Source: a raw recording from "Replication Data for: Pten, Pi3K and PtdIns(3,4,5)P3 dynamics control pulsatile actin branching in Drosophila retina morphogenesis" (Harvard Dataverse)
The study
The authors film living Drosophila retinas (pupal, inferred; exact age not recorded) to study the lipid PIP3, the enzymes that make it (Pi3K) and remove it (Pten), and the actin and myosin machinery. Wild-type eyes are compared with pten3, Pi3K21B and Rac1 Rac2 mutants, Rac1 overexpression and Pi3K-CAAX clones.

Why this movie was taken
It is one of several recordings of the PIP3 sensor in eyes mutant for Rac1 and Rac2 (EGUF method), for comparison with the same sensor in other genotypes. Grey is tGPH, a GFP-tagged PH domain that reports PIP3; there is no separate junction marker. The single panel is a face-on confocal view of ommatidia, each normally four cone cells inside two primary pigment cells, surrounded by lattice cells and bristles. There are 64 frames about 60 s apart, 0 to 63 min, at 0.106 µm per pixel. No stimulus is recorded. Frames are Gaussian-smoothed, z-aligned maxima of two projections, apparently from different depths, so depth is lost. The eye is curved: dark edges, changes in visible area or fading can reflect focus drift or bleaching, and sudden whole-field jumps are probably stage, focus or animal movement.

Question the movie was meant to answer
Without Rac1 and Rac2, where is the PIP3 sensor signal in the retinal epithelium, and does it change over about an hour?

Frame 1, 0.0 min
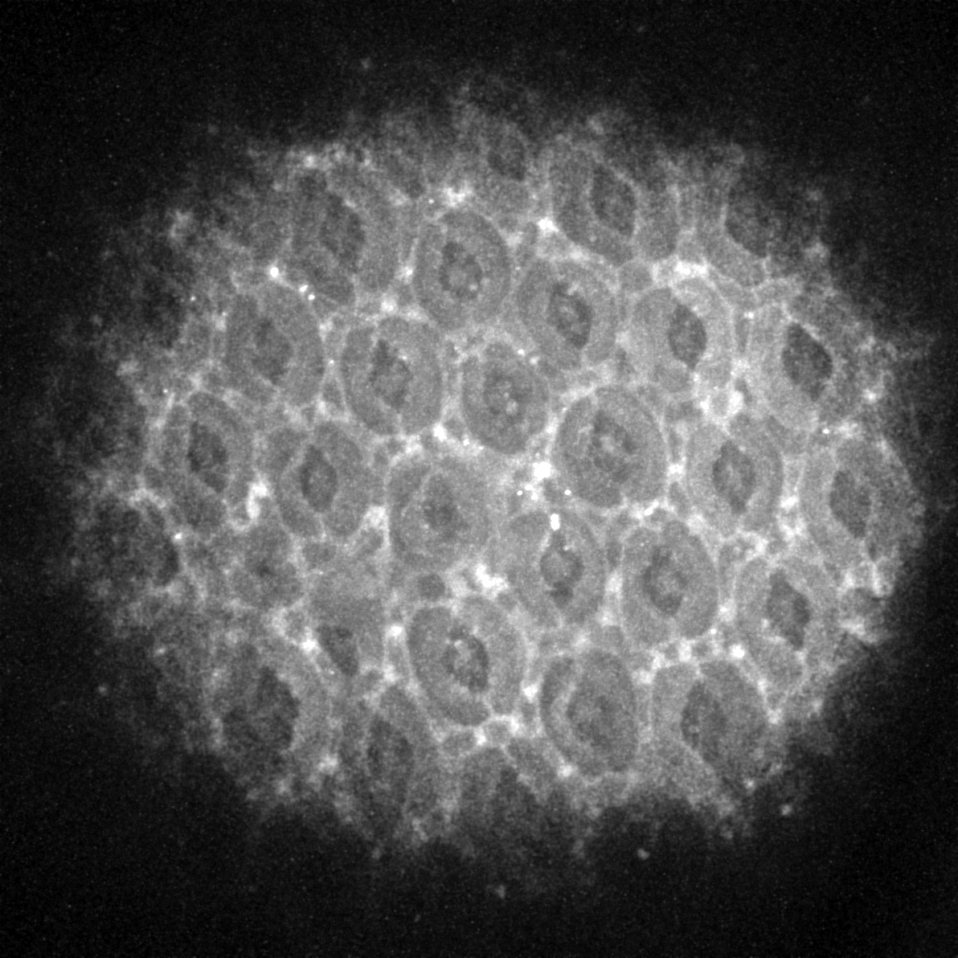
The Drosophila retina is an epithelium of repeating ommatidia. In each, two primary pigment cells wrap four cone cells, and a lattice of narrow secondary and tertiary pigment cells and bristle groups separates neighbours. In wild-type retinas, lattice cell contacts are known to lengthen and shorten over minutes as protrusive branched actin alternates with actomyosin contraction. Pi3K makes PIP3 at the plasma membrane and Pten removes it. PIP3 can recruit activators of Rac, and Rac drives branched actin through SCAR and Arp2/3, so this eye, mutant for Rac1 and Rac2, tests whether the PIP3 pattern persists without them. The related GTPase Mtl may still supply some activity.

At the start, tGPH is strongest in the lattice, as irregular patches and bright foci between ommatidia. The paired primary cells carry an even, intermediate signal with faintly brighter outlines, and the cone cell groups are mostly dimmest, some with a brighter centre. PIP3 is therefore probably enriched at lattice membranes even without Rac1 and Rac2, although tGPH also has a cytosolic pool, and tightly packed or folded membranes, merged across depths here, would brighten too. The primary cells still enclose the cone cells, but the lattice looks uneven, wide in places and pinched in others, suggesting imperfect packing. One frame cannot show whether these patches are stable or pulsing.

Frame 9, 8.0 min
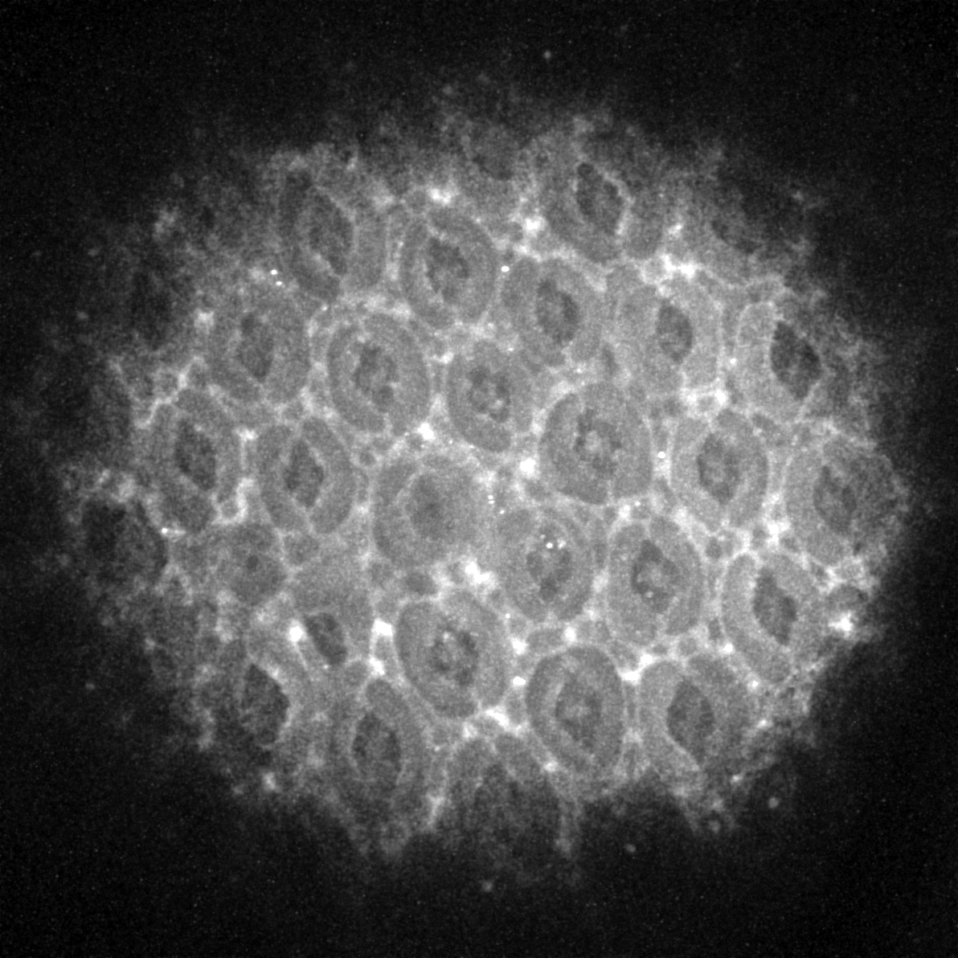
The lattice keeps its elevated tGPH over these eight minutes, but its bright patches are uneven in time. The large patch at the lattice corner just below the central ommatidium and the bent bright strip further toward the left margin both persist, while the broad patch between two ommatidia on the right shrinks and other corners lower in the eye become more prominent. Neighbouring sites changing in opposite directions argues against bleaching alone, so local PIP3 turnover by Pi3K and Pten probably continues without Rac1 and Rac2. Local membrane folding or a slight focal tilt could also contribute.

A compact bright focus at the rim of one central ommatidium lasts through about 5 min and is gone by 7 min, whereas small puncta over its cone cells remain. These may be endosomes or membrane accumulations; tGPH alone cannot say.

The primary cells stay evenly labelled and still enclose the cone cells, and no neighbour exchange is evident. The pattern therefore looks stable tissue-wide, with local fluctuation not yet shown to be rhythmic.

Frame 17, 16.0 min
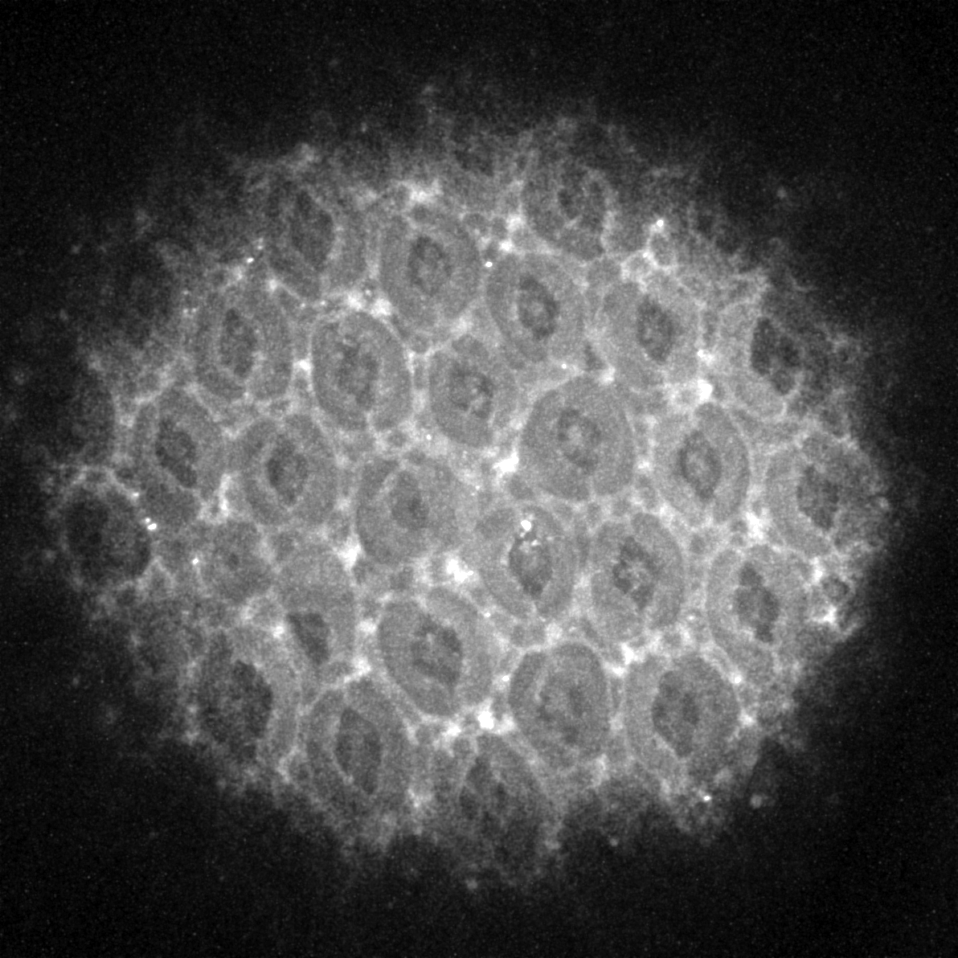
PIP3 probably keeps turning over locally in the lattice, where tGPH enrichment changes corner by corner over minutes rather than across the whole eye. The large patch below the central ommatidium persists, but the bent strip toward the left margin shrinks, and a bright corner in the lower left, strong until about 11 min, has largely faded by 13 min. Meanwhile a corner in the upper left brightens by 13 min, and on the right a diffuse patch condenses into a compact one by 15 min. These opposing changes fit asynchronous Pi3K and Pten activity without Rac1 and Rac2, although changes in cell shape or membrane folding could concentrate the sensor too. The upper-left corner is relighting rather than lighting for the first time: it held a bright focus about 2 µm to one side from 1 to 5 min, which had faded by 7 min. That is recurrence at one corner, but perhaps not of the same membrane.

In one central ommatidium, the compact rim focus that was gone by 7 min is back in the same place by 11 min and stays bright to 16 min. It appears to lie on the seam where the two primary cells meet, so a recurring membrane fold there, or endosomes gathering at it, are both possible. The primary cells remain evenly labelled, and no neighbour exchange is evident.

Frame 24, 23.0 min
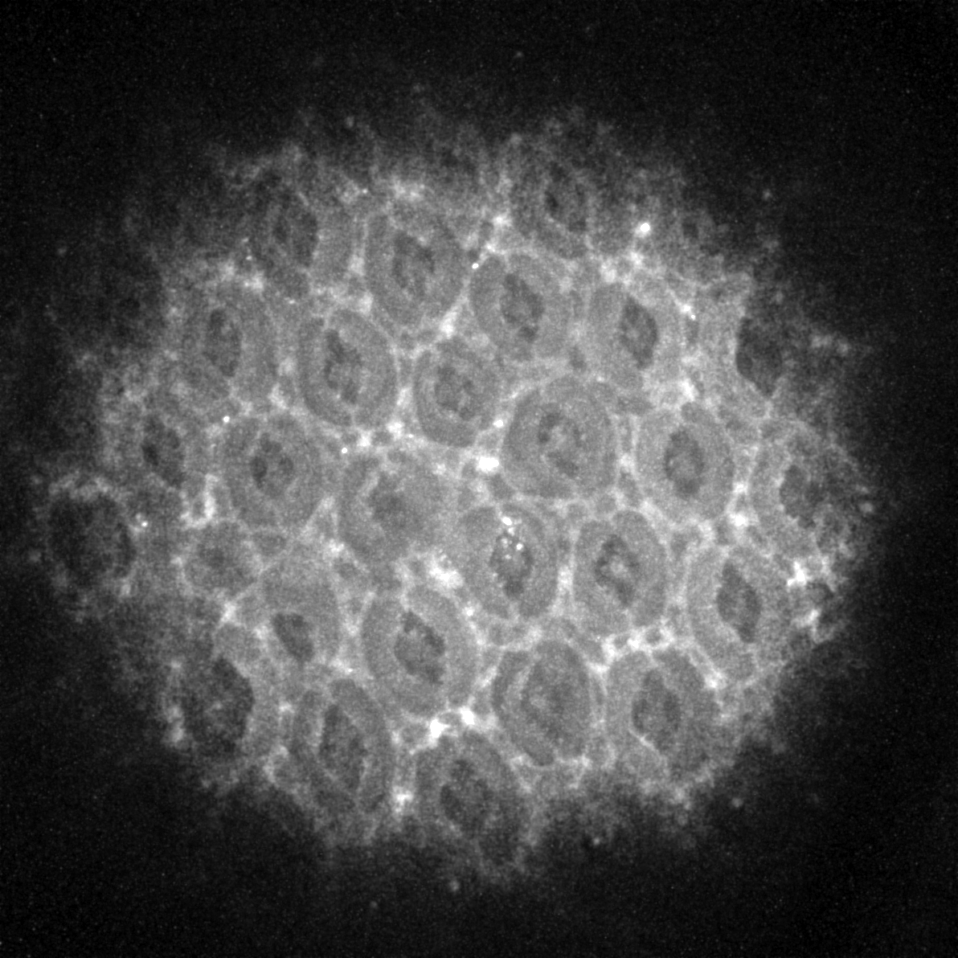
Individual lattice corners are probably gaining and losing PIP3 in separate episodes, because tGPH now falls at two sites that brightened earlier while rising at others. The upper-left corner that brightened by 13 min stays lit to about 21 min, shifting between two adjacent foci, and has faded by 23 min, its second rise and fall after the one in the first minutes. The compact patch on the right loosens at 17 to 18 min, gathers again at 19 min and is weak by 23 min. These unevenly spaced episodes are transients, not yet a rhythm. Meanwhile, the lattice above the lower-right ommatidium goes from a few foci to a nearly continuous bright strip at 21 to 22 min, then a chain of foci around small, dim cell profiles at 23 min. Membrane rearrangement around those cells could contribute as well as local Pi3K activity.

The patch below the central ommatidium persists but is more diffuse. The focus at the rim of the nearby ommatidium lasts throughout: it shrinks at 21 min, is compact again at 22 min and looks irregular, with extra puncta around it, at 23 min. A structure that stays in one place this long is more easily a membrane fold than a passing vesicle. The primary cells remain evenly labelled, and no neighbour exchange is evident.

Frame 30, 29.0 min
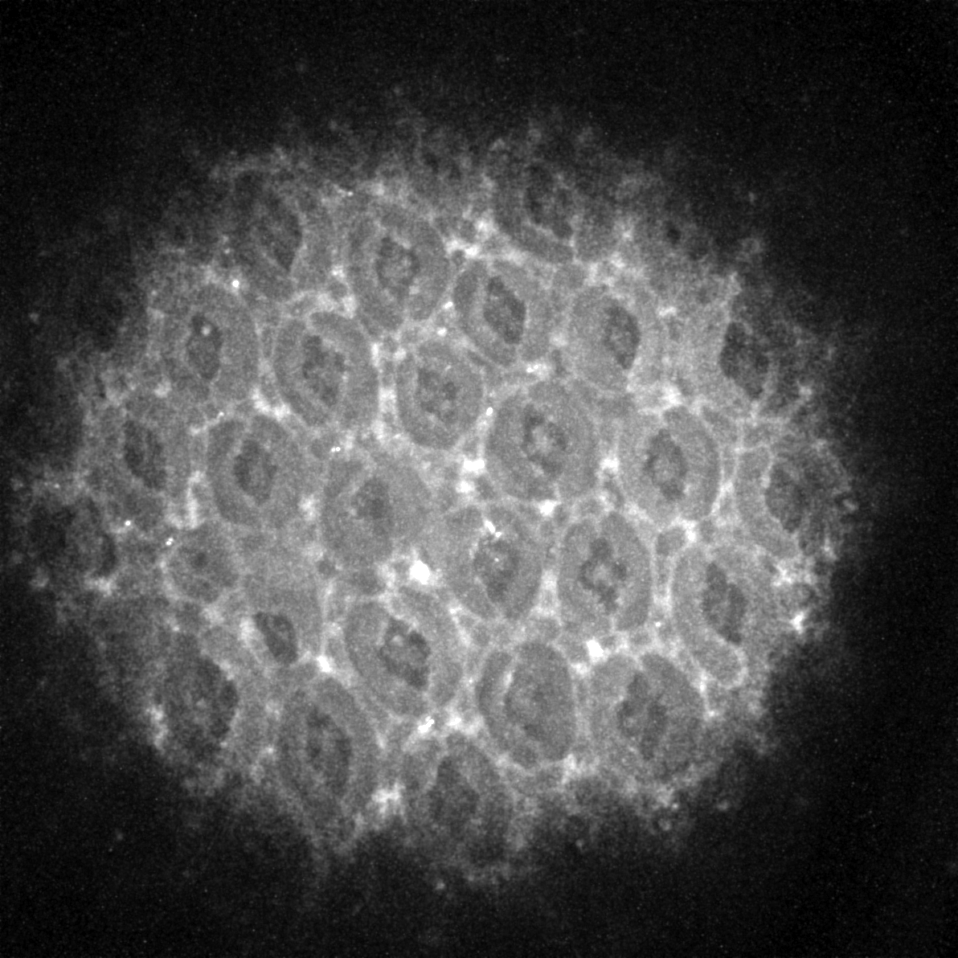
PIP3 at the lattice patch below the central ommatidium probably dips and recovers. tGPH there is bright at 24 min, spreads and weakens around 25 to 26 min, then gathers into a compact, intense focus by 28 to 29 min. This is the clearest recovery so far at a persistent site, but a single dip is not a rhythm. Cell contraction or membrane folding could equally concentrate the sensor, and without a junction marker these cannot be separated.

Elsewhere, the chain of foci above the lower-right ommatidium collapses mainly to one compact spot, and a lattice corner in the lower left that is prominent through 27 min weakens by 29 min. The lattice thus keeps redistributing tGPH site by site without Rac1 and Rac2.

Puncta persist over the central cone cells, and the ommatidium to their lower left gains a bright punctum at 26 to 27 min that is weaker by 29 min, perhaps vesicular. The primary cells remain evenly labelled, and the whole eye shifts slightly without neighbour exchange.

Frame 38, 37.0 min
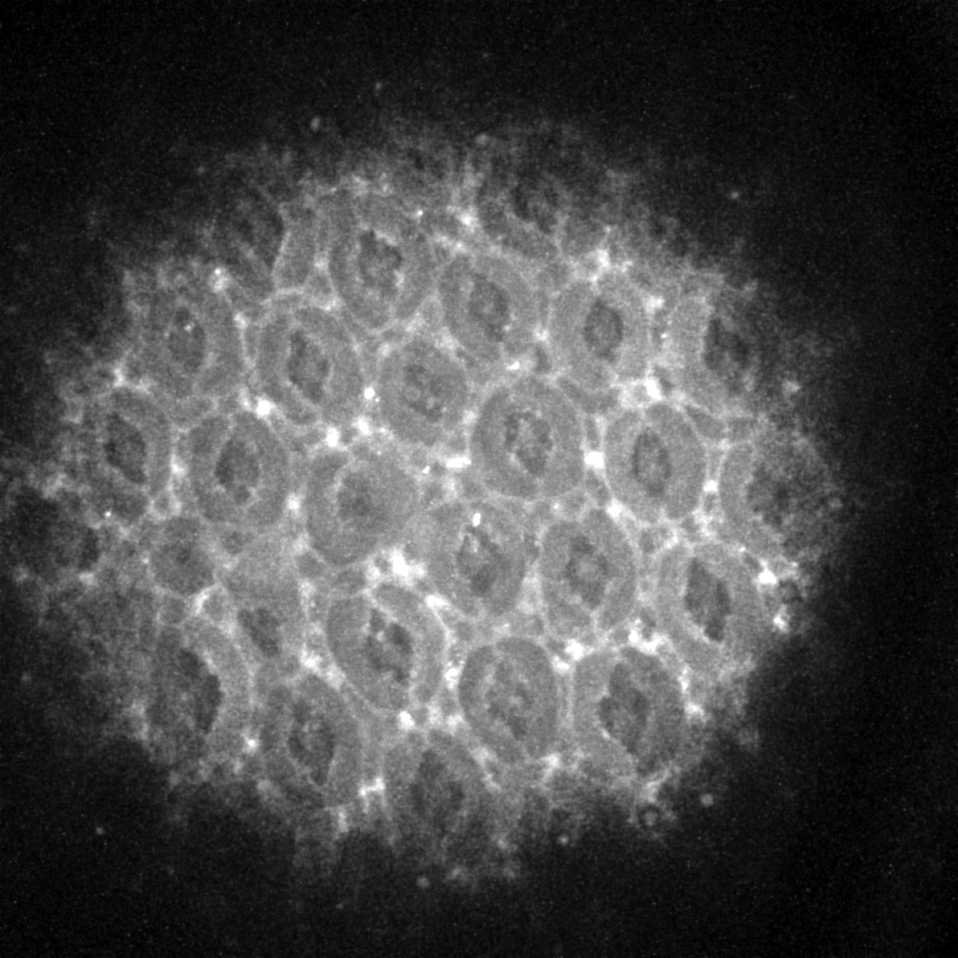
Two lattice corners that had lost tGPH probably regain PIP3, the clearest sign so far that a single site can cycle. The corner to the right of the ommatidium just above and right of centre was bright for about the first 12 min and faint around 18 to 26 min; it rises again from 27 to 29 min and stays bright. The corner just above the lowest central ommatidia, beside the lower central one, was bright for the first 15 min and dim by 25 to 35 min; it relights within about a minute at 36 min. Its abruptness contrasts with the slow rise of the first, so the two need not share a timer.

The lattice above the lower-right ommatidium also weakens and spreads by 32 to 34 min, then bright foci return at 36 to 37 min, again partly around small, dim cell profiles. Repeated crowding or folding of these small cells' membranes could look the same as new PIP3. A corner diagonally below the first flares at 33 min and fades soon after, and the patch below the central ommatidium persists, broadening by 37 min. Such unsynchronised behaviour still favours local control without Rac1 and Rac2.

Beside the central cone cells, the rim focus draws out along the seam between the primary cells at 33 min, breaks into puncta and is one compact focus again at 37 min, which fits a changing membrane fold or clustered endosomes. Primary cells remain evenly labelled, without evident neighbour exchange.

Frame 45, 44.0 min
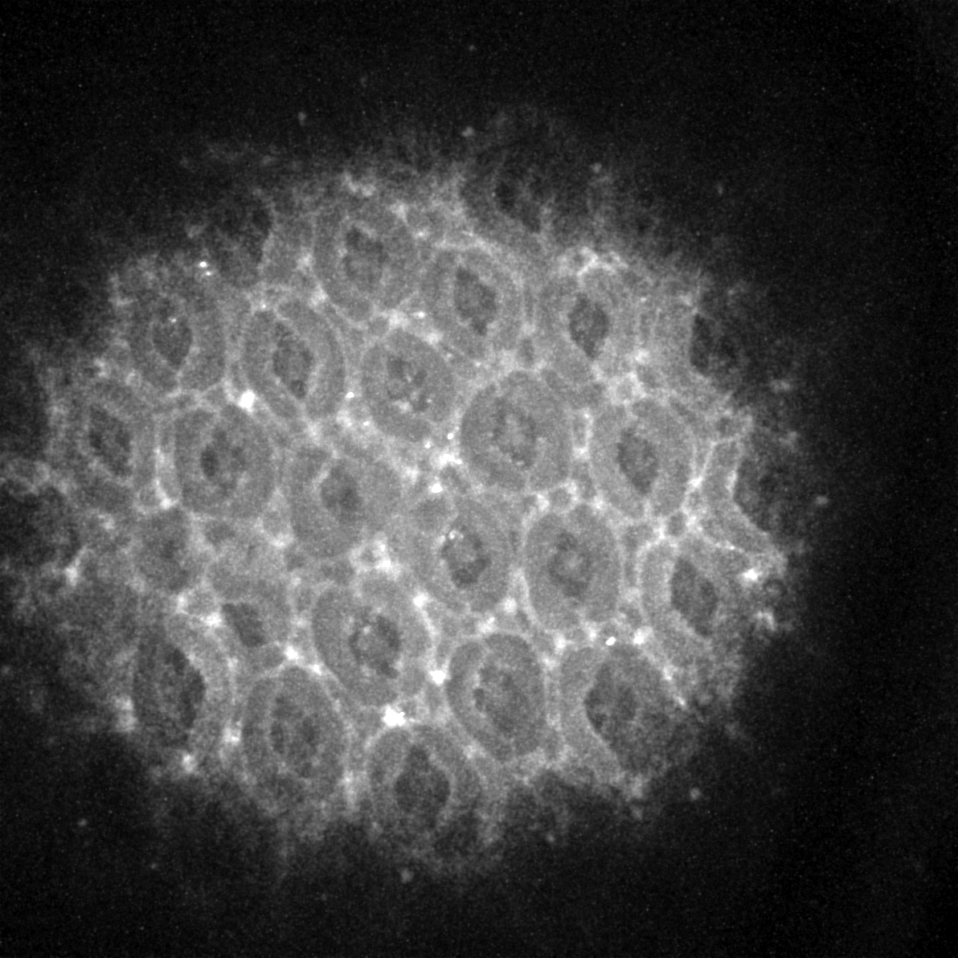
PIP3 enrichment probably subsides at several lattice sites that had been prominent, while holding or building at others. The second episode above the lower-right ommatidium runs its course: tGPH spreads along the strip at 38 to 39 min, gathers into compact foci by 40 to 42 min, and leaves small spots by 44 min. The corner right of the ommatidium just above and right of centre, lit for the second time since about 29 min, weakens from 39 min and is nearly lost by 42 to 43 min, so this episode lasted roughly 12 min. The patch below the central ommatidium, the most persistent so far, is also much reduced by 44 min. In contrast, the corner above the lowest central ommatidium enlarges into a bright patch, and the next corner up, relit at 36 min, becomes a compact, intense focus.

These opposing changes still fit local Pi3K and Pten balance without Rac1 and Rac2. However, the eye shifts and its right margin darkens as thin cell outlines emerge there, so changing focus may exaggerate the fading.

Beside the central cone cells, the rim focus that had been present since 11 min is missing at 38 min, back at 39 min as a line about 2 µm long, and gone from 40 min. Losing and regaining it within a minute is faster than most lattice changes and fits a fold tipping in and out of the imaged layer, or a moving endosome. Primary cells stay evenly labelled, without evident neighbour exchange.

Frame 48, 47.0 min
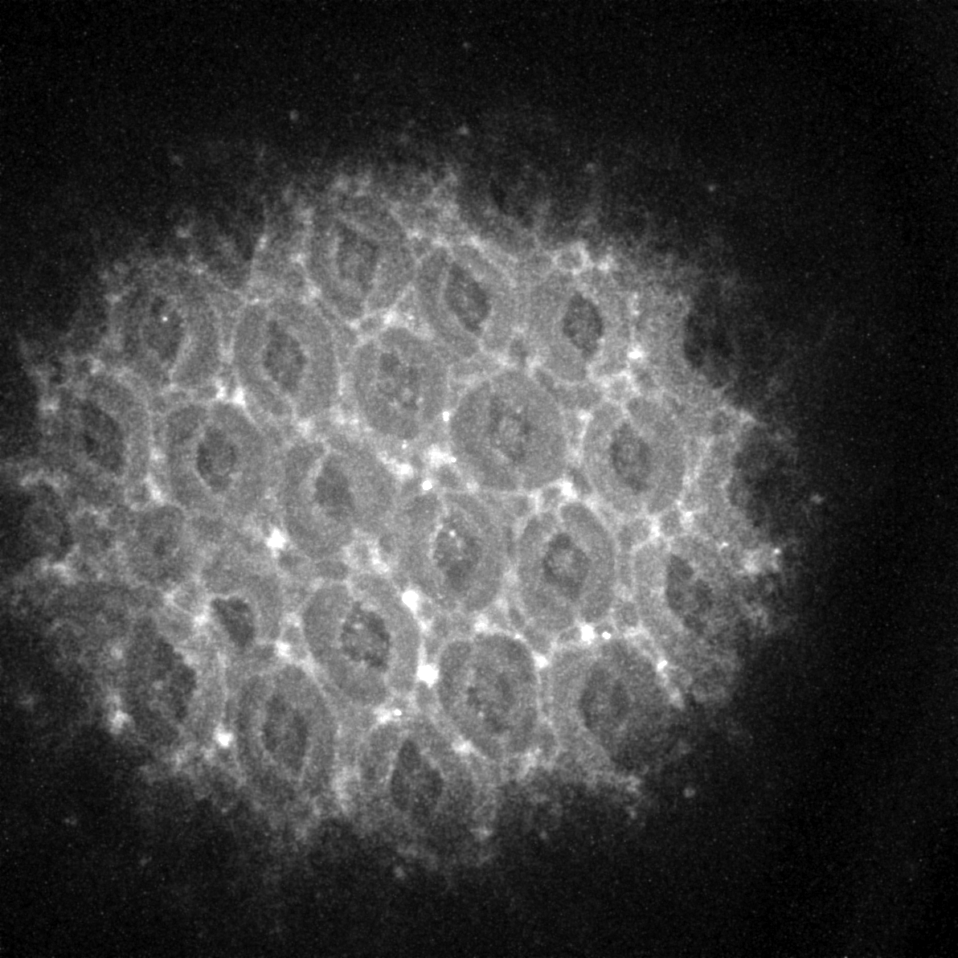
PIP3 enrichment probably subsides at one lattice corner while it holds or builds at others. The corner above the lowest central ommatidium, which had grown into a large bright patch by 44 min, shrinks at 45 min and is down to smaller foci by 47 min. The next two corners up that side of the lattice, already bright before 44 min, become more compact and intense, and a corner farther left goes from weak to bright by 47 min. Focus change alone would not easily dim one corner and brighten another. Still, nothing shows signal passing between them, and contraction or membrane folding could concentrate the sensor.

Above the lower-right ommatidium, the foci redistribute: the right-hand one weakens while those to its left become compact and bright. This may be the start of a third episode there.

In the central ommatidium, the rim focus stays absent. A round punctum over the cone cells is bright at 45 min and weak by 46 min, and one flank of the cone cell group gains a bright edge from about 44 to 47 min. That edge follows the contact between cone and primary cells, so it probably reports PIP3 or overlapping membrane at that contact rather than a vesicle. Primary cells remain evenly labelled, without evident neighbour exchange.

